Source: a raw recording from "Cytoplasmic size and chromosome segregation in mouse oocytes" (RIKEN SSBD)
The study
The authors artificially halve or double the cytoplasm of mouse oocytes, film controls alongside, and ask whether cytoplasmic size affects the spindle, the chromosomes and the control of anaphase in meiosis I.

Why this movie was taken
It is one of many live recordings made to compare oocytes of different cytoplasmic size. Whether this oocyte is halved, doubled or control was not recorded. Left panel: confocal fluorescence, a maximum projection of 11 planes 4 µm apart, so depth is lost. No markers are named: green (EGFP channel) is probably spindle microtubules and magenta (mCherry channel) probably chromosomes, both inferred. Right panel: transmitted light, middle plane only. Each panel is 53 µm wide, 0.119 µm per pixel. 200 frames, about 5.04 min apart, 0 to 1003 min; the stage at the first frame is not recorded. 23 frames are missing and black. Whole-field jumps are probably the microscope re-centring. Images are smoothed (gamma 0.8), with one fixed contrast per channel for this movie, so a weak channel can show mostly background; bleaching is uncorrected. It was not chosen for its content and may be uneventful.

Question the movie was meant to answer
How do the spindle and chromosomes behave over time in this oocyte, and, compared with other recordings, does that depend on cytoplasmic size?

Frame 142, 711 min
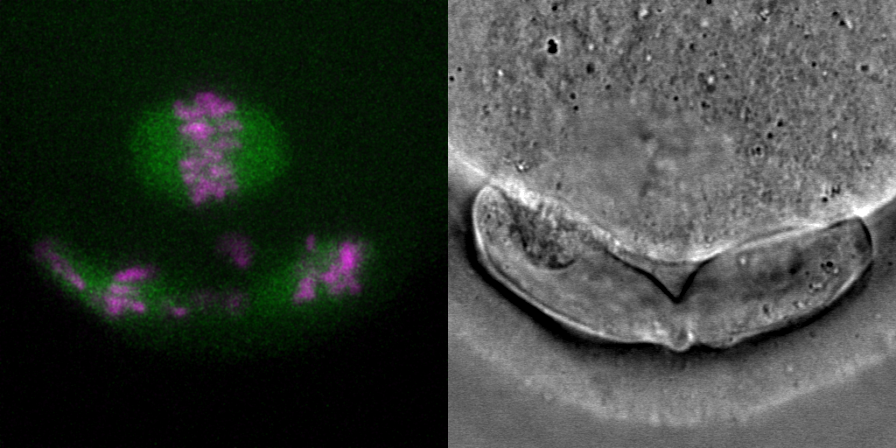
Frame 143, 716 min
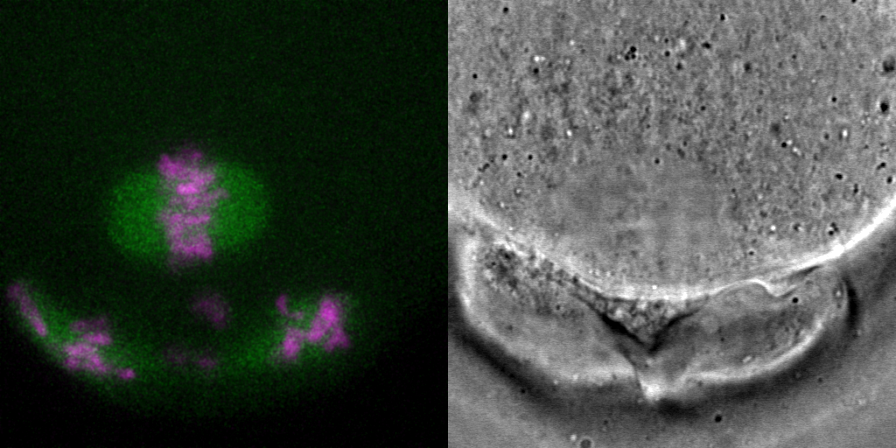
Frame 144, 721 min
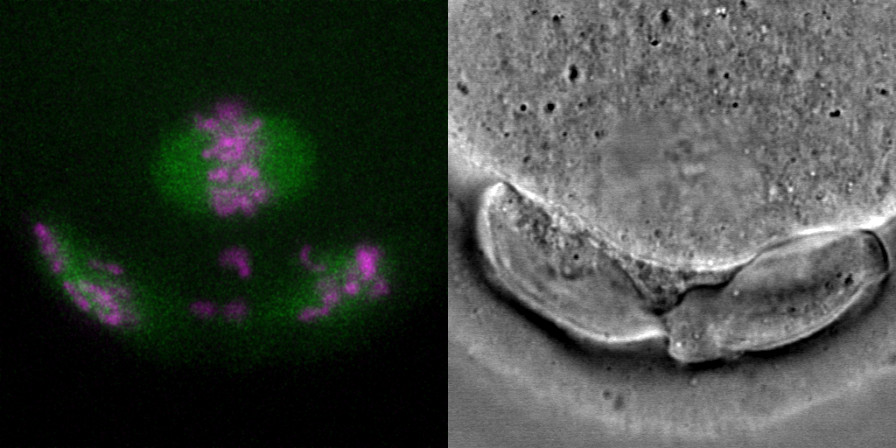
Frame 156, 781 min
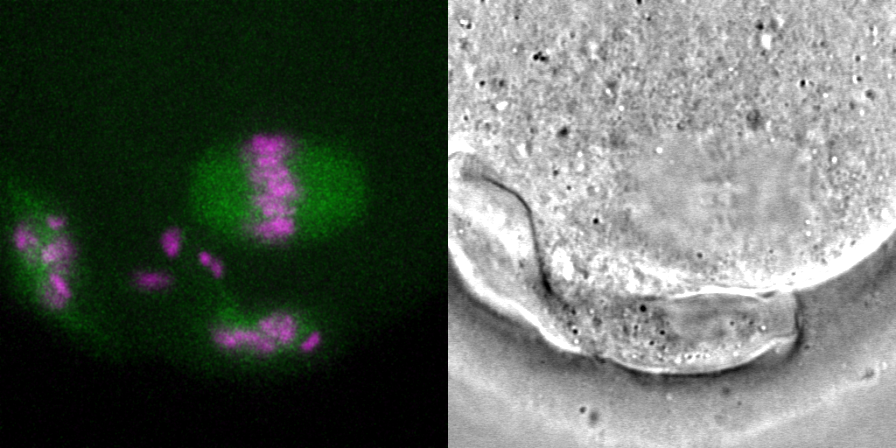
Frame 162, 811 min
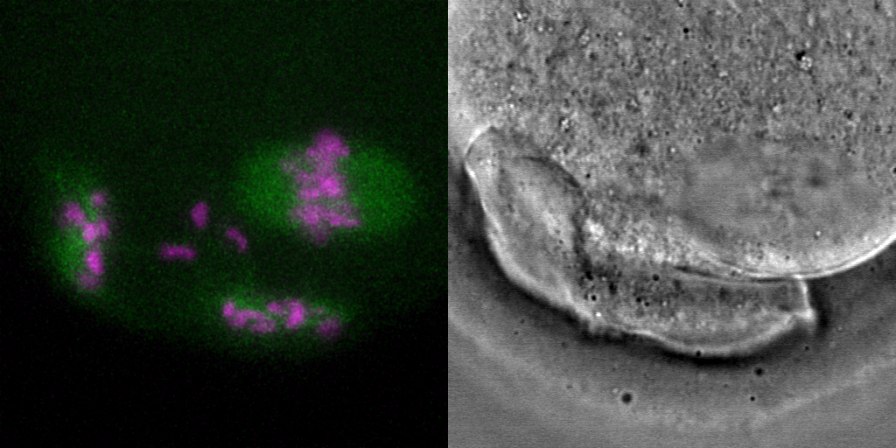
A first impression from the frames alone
The polar body attempts a division as the oocyte aligns its second spindle, then apparently reverses it. Frames: the polar-body chromatin spreads along the outer face by 685 min and forms two main clusters by 711 min. Furrows indent both faces at 706-721 min. The clusters reach about 35 µm apart, then return to about 17 µm as the inner boundary fades, leaving one smooth body by 1003 min. The attempt falls in the same half hour in which the oocyte's plate forms at about 706 min. Knowledge: the oocyte is held at metaphase II by Emi2-dependent APC/C inhibition, and first polar bodies often fragment or degenerate. Inference: a large polar body may inherit enough Cdk1, RhoA and microtubule machinery to run on the oocyte's timetable without holding the arrest. The furrow may regress because no organised midzone links the clusters. Projection and rotation could exaggerate the return of the clusters.

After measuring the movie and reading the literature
A polar body pinches, then rounds up again
In one mouse egg cell, the small discarded cell (the polar body) sorted its chromosomes and spindle fibres into two groups and pinched almost in half, then lost the pinch and ended with the outline of one rounded cell, while the egg itself kept its second spindle and did not divide again.

What cannot be tested comes first. There is one polar body to follow (1 of 1; the three other movies opened offer none), and no marker for actin, RhoA, Cdk1 or sister chromatids. The claim is therefore about the shape and partition of one cell, not about polar bodies or size.

A polar body is the small cell in which an egg discards half its chromosomes. While this oocyte rebuilt its spindle and formed a second metaphase plate, the polar body's half-spindle became one continuous microtubule lens along the surface (frames 132-137). At 685 min the membrane is smooth. After three missing frames, at 706 min, chromatin and microtubules are in two groups and opposed indentations have thinned the body from about 12 to 3.4 µm in a single transmitted-light plane. The neck stays about 2.6-6 µm until 726 min and widens to about 7 µm by 736 min. A bleb interrupts the outer notch at 711-716 min.

The groups part from 22 to 32 µm. The oocyte's spindle does not foreshorten during this time, so whole-cell tilt is not the cause. Microtubule signal between them falls from 61 to the cytoplasmic 13 by 726 min, though it rises modestly after 880 min.

The cleft then relaxes. A seam lasts to about 816-852 min, and at 988 min one smooth oval holds all polar-body chromatin in projection. Early closing, to 24.6 µm, occurs without oocyte tilt, but the polar body slides over the oocyte and may tilt itself; closing after 837 min is confounded by rotation. Two bodies stacked in depth are not strictly excluded.

The observation is confirmed with corrections: 32 rather than 35 µm, slower reversal, and microtubules that split too. The interpretation is partly supported. An abortive division is my preferred reading (about 50%). The main rival is a polar body that stayed in M phase, each chromatin group shaping its own cortex as in MII eggs (PMC3179692). Persistently condensed chromosomes and the absence of a visible plate favour that rival. Missing midzone as the cause of regression is compatible with the timing, no more. The large-polar-body premise is not supported: size ratios point both ways (0.40-0.49 final, 0.58-0.71 flattened; controls 0.41-0.43, PMC7341875).

The dataset abstract does not mention this; the paper itself was unavailable. The nearest paper opened is PMC8448345, a furrow between chromatid groups in activated eggs. What remains new is a reversible version inside one first polar body. Polar-body division in general is old knowledge. Three-dimensional membrane, actin and chromatid imaging would decide.

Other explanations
(a) M-phase polarity without anaphase (30%): two chromatin groups each shape the cortex above them and a fold forms between. For: chromosomes of MII eggs induce cortical actin caps and myosin rings (PMC3179692); chromosomes stay condensed; the gap lacks microtubules. Against: does not itself explain why the lens splits and the groups part by 32 µm. Untested, no actin marker.
(b) Blebbing, fragmentation or degeneration (15%): for: heavy ruffling from 595 min, a granular pocket, a bleb in the notch, late loss of microtubules. Against: one cleft placed between two chromatin-microtubule units, and no fragment detaches.
(c) Projection or tilt as the whole cause (5%): against, the cleft is in the single-plane transmitted-light image and the oocyte spindle does not foreshorten while the groups part. It may contribute much to the closing, especially after 837 min. Two bodies stacked in depth at the end are not strictly excluded.

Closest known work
Nearest paper opened: PMC8448345 (passages). Same: a furrow ingresses between two chromatin groups drawn to polarised cortex in mouse oocytes. Differs: activated egg in anaphase II, with a central spindle and RhoA shown, and the division is of the egg. Left as new here: the event is inside a first polar body, the gap has no microtubule bundle, and the cleft reverses; all in one cell.
PMC3179692 (opened, passages): chromosomes induce caps and rings in MII eggs; a possible mechanism, no polar-body division in the passages read.
PMC7341875 (opened, passages): polar-body size ratios; no polar-body division in the passages returned.
PMC4074394 and PMC3256179 (not opened, abstracts only): large or symmetric first divisions of the oocyte itself.
General knowledge, not tested: first polar bodies can divide in several animals and often fragment in mouse.

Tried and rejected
Whole-cell tilt as cause of parting: rejected (oocyte spindle length and plate width steady). Tilt of the polar body alone: not excluded. Missing frames: affect onset only; the cleft is seen in frames 141-145. Spliced or repeated frames: none. Bleaching as cause of the green gap: rejected, since lobes and oocyte spindle stay bright. Maximum projection as cause of the gap: it can add signal but not hide a bundle within the imaged depth; a bundle outside the 11 planes could be missed. The gap was sampled up to 7 µm outward from a straight chord, so a more strongly curved bundle could be missed. Doubled oocyte: not supported (59-73 µm; L9 gives 62-76 µm), though outlines are partial and several L20 fits and one L33 fit failed. Frames 145, 154 and 160 touch the image edge. My first version described a 10 to 32 µm parting; the 10 µm was two segmented pieces of one mass and is withdrawn. Ten searches found no report, but they match titles and abstracts only.

